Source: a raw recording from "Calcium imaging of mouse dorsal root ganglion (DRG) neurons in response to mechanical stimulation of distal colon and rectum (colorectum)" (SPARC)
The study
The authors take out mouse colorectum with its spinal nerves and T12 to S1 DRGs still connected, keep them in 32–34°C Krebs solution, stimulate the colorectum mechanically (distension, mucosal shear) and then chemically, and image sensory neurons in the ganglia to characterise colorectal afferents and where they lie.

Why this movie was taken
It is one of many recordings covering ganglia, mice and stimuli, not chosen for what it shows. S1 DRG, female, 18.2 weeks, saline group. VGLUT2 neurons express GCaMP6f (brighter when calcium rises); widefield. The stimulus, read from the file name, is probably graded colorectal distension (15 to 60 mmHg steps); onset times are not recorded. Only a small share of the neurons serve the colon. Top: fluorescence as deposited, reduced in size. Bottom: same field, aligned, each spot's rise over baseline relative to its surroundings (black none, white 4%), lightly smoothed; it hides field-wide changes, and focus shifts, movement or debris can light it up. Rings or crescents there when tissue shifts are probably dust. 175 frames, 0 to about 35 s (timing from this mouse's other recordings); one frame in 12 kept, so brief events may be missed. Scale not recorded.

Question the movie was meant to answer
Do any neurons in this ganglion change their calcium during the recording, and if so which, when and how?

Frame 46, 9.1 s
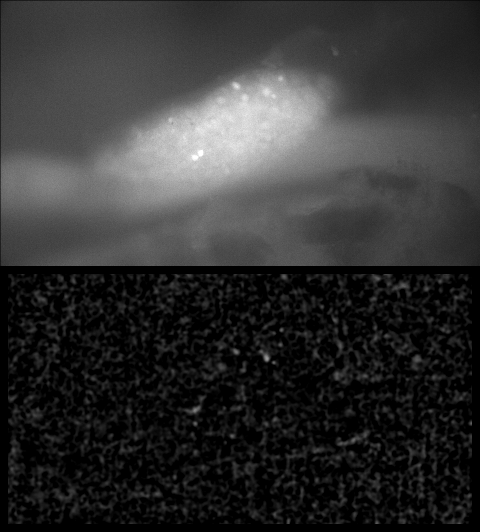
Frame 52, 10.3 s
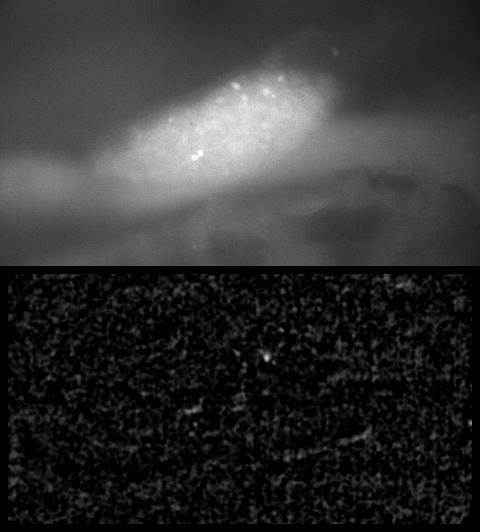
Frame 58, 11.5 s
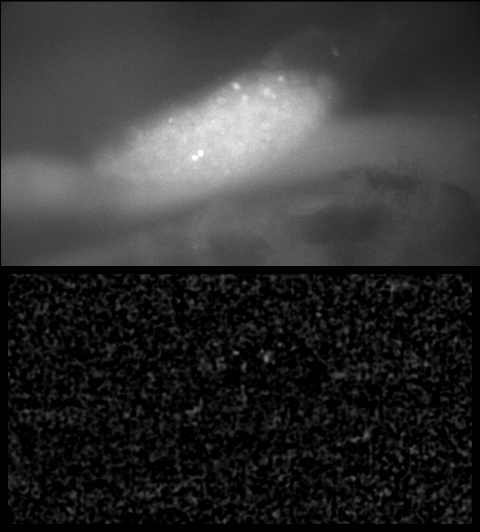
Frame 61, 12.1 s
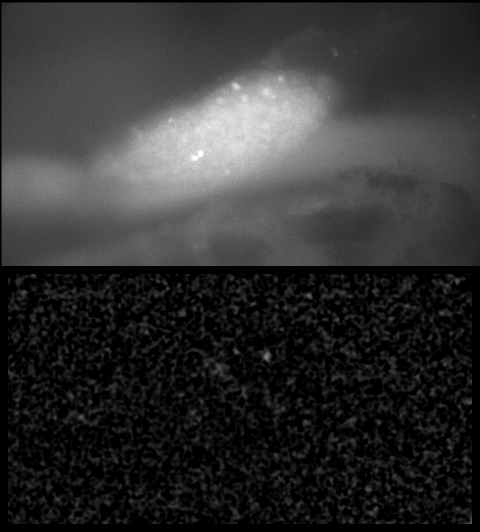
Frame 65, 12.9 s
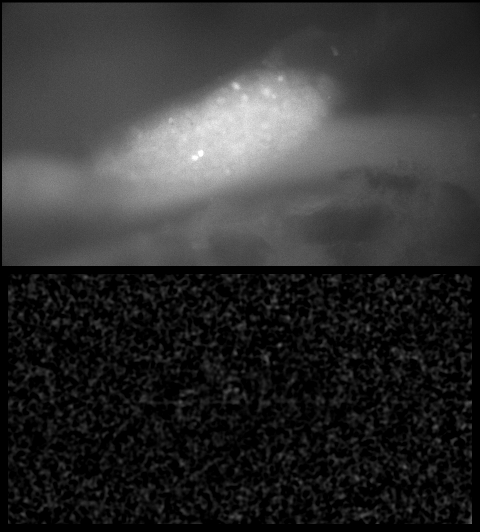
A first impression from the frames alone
One neuron goes from isolated late events to onset bursting to sustained calcium across four growing displacements. Seen: small brief spots at about 8.6, 9.7 and 14.8 s, late in the first two ganglion displacements; bright from about 17.7 s at the start of the third; at the map's ceiling for most of about 25.7 to 29 s during the fourth. So both size and latency change: roughly 3.5 s or more after onset in the first two, almost none in the third. Known: this preparation has been used with 5-second pressure steps, and stretch-sensitive colorectal afferents can code pressure. Inference: graded pressure coding near threshold, or sensitisation by repeated stretch, in one cell. Clipping at 4% and missing pressure records limit any tuning curve, and a build-up of spontaneous bursting is not excluded.

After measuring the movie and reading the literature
Gut sensory neuron fires more with stronger stretch
In two runs, one sensory nerve cell fired little during the first stretch step of the gut and most during a later one, but the second run peaked at the third of four steps, so this looks like ordinary, variable stretch sensing and gives no good evidence of the cell becoming sensitised.

First, what came out against the reading or could not be tested. Pressure was not recorded and step size always rises with order, so graded coding and sensitisation cannot be separated by design. Firing in the main run is not tied to the steps by circular shift (p=0.14; repeat p=0.02). Shear locking fails in both shear movies (p=0.10 and 0.51). The step-1 event in the repeat is matched by 1.7% of 575 control spots.

What is seen is one cell in two distension runs. The small soma below the bright pair is nearly invisible at rest and lights up as a compact disc. In the main run its mean rise over the four displacement steps was 1.3, 0.4, 6.8 and 10.1%, with isolated transients at 8.4, 9.7 and 14.7 s, a burst at the start of step 3 and a plateau in most of step 4. None of 530 control spots matched it at any step. The first reader's description is right, with two additions: the cell stayed active between steps 3 and 4, so the last latency has no meaning, and it kept firing after the last step.

In the other distension recording the soma at the same offset from the bright pair gave 0.3, 1.5, 3.6 and 2.0% over four steps. It is a separate run, not the second camera. Step rank correlates with response in both (rho 0.8 each, p=0.03 together), but step 2 is below step 1 in the first and step 4 below step 3 in the second. Stronger activity in later steps repeats; sustained activity in step 4 does not, which disfavours cumulative sensitisation. Earlier onset is firm only from step 2 to step 3 of the main run, since the repeat's step-2 latency depends on the threshold.

The isolated transients are the size reported for single action potentials, so I infer that the long 'latency' in weak steps is the time of a first spike near threshold. The same laboratory reports only a few spikes over seconds at threshold and classifies cells by these same 15-60 mmHg steps. A variable stretch-sensitive afferent explains the data and is a known kind of cell. Ongoing bursting remains a live rival, because events occur without displacement and before shear. That the cell is an S1 muscular-mucosal afferent, a class reported absent there in 2019, is not supported. No other ganglion opened shows a matching cell (0 of 2, six spots each).

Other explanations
1) Sensitisation by repeated stretch (about 10%). For: build-up over the main run and activity in the gap before step 4 and after it. Against: in the repeat step 4 is weaker than step 3 and gap means are low (-0.3 to 0.4%). The deciding test, randomised or equal steps, is not in the movies opened.
2) Ongoing bursting that happened to build up (about 20%). For: on-off p=0.14 in the main run; events without displacement in both distension runs (30.8-33.8 s; 32.4 and 34.6 s); an event at 0.8 s, before shear, in Lyr2_3, and firing not tied to shear in either shear movie. Against: silence before step 1 in both distension runs, repeat p=0.02, prompt restarts at repeat steps 3 and 4.
3) Afterdischarge or gut contraction stretching the ending between steps (may contribute, untested). The Krebs text read in PMC7991386 lists no muscle blocker, while the dissection Krebs in PMC6513768 lists nifedipine. No gut image or pressure trace.
4) Motion or focus (<3%). For: correlation with displacement 0.72 and sharpness -0.66, and one near-saturated neighbour dims by about 1.5%. Against: 0 of 530 control spots match it, compact disc, events while the ganglion is still.
5) Same trial seen by the second camera: rejected, step times and event trains differ (largest correlation 0.19).

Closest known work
Nearest: PMC6513768 (opened), same laboratory and a closely similar preparation, 791 colorectal afferents, 5 s steps of 15-60 mmHg plus shear. Same: graded distension read in single somata, single-spike transients >3%, only a few spikes over seconds at threshold. Differs: classes, with no within-cell step-by-step latency in the passages read; muscular-mucosal cells reported absent from S1. What is left as new: one cell's step-by-step record, no new principle.
PMC7991386 (opened): source paper, same stimuli and classes; L5-S1 pooled in the class comparison.
PMC3791392 (opened in passages): stretch-activated mouse rectal afferent endings, low-threshold and wide dynamic range; endings, not somata.
Single-fibre papers cited in these were not opened.

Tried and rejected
Focus, motion, dust, saturation and display clipping: rejected for the events. Projection, averaging or excerpting: the events are in the top panel without projection, and the lower map's smoothing and 4% ceiling do not enter the numbers; spatial reduction cannot make a spot that only this soma shows. Keeping one frame in 12 (about 0.2 s) blurs latency by about 0.2 s and hides spikes, so peak counts are lower bounds and the first spike of a step could have been missed, but not a rise of 4-5% that decays over about 1 s. Monotonic pressure curve: rejected in both runs (step 2 < step 1 in the main, step 4 < step 3 in the repeat). Smooth latency code: not supported. Low-threshold and muscular-mucosal labels: not supported. Shear response: 0 of 2 movies pass. Neighbours: N2 rises in main step 4 only (4.1%) and N3 gradually (to 2.5%) but neither repeats in Lyr2_2, where they may be out of focus. T13 and T12: weak negative.

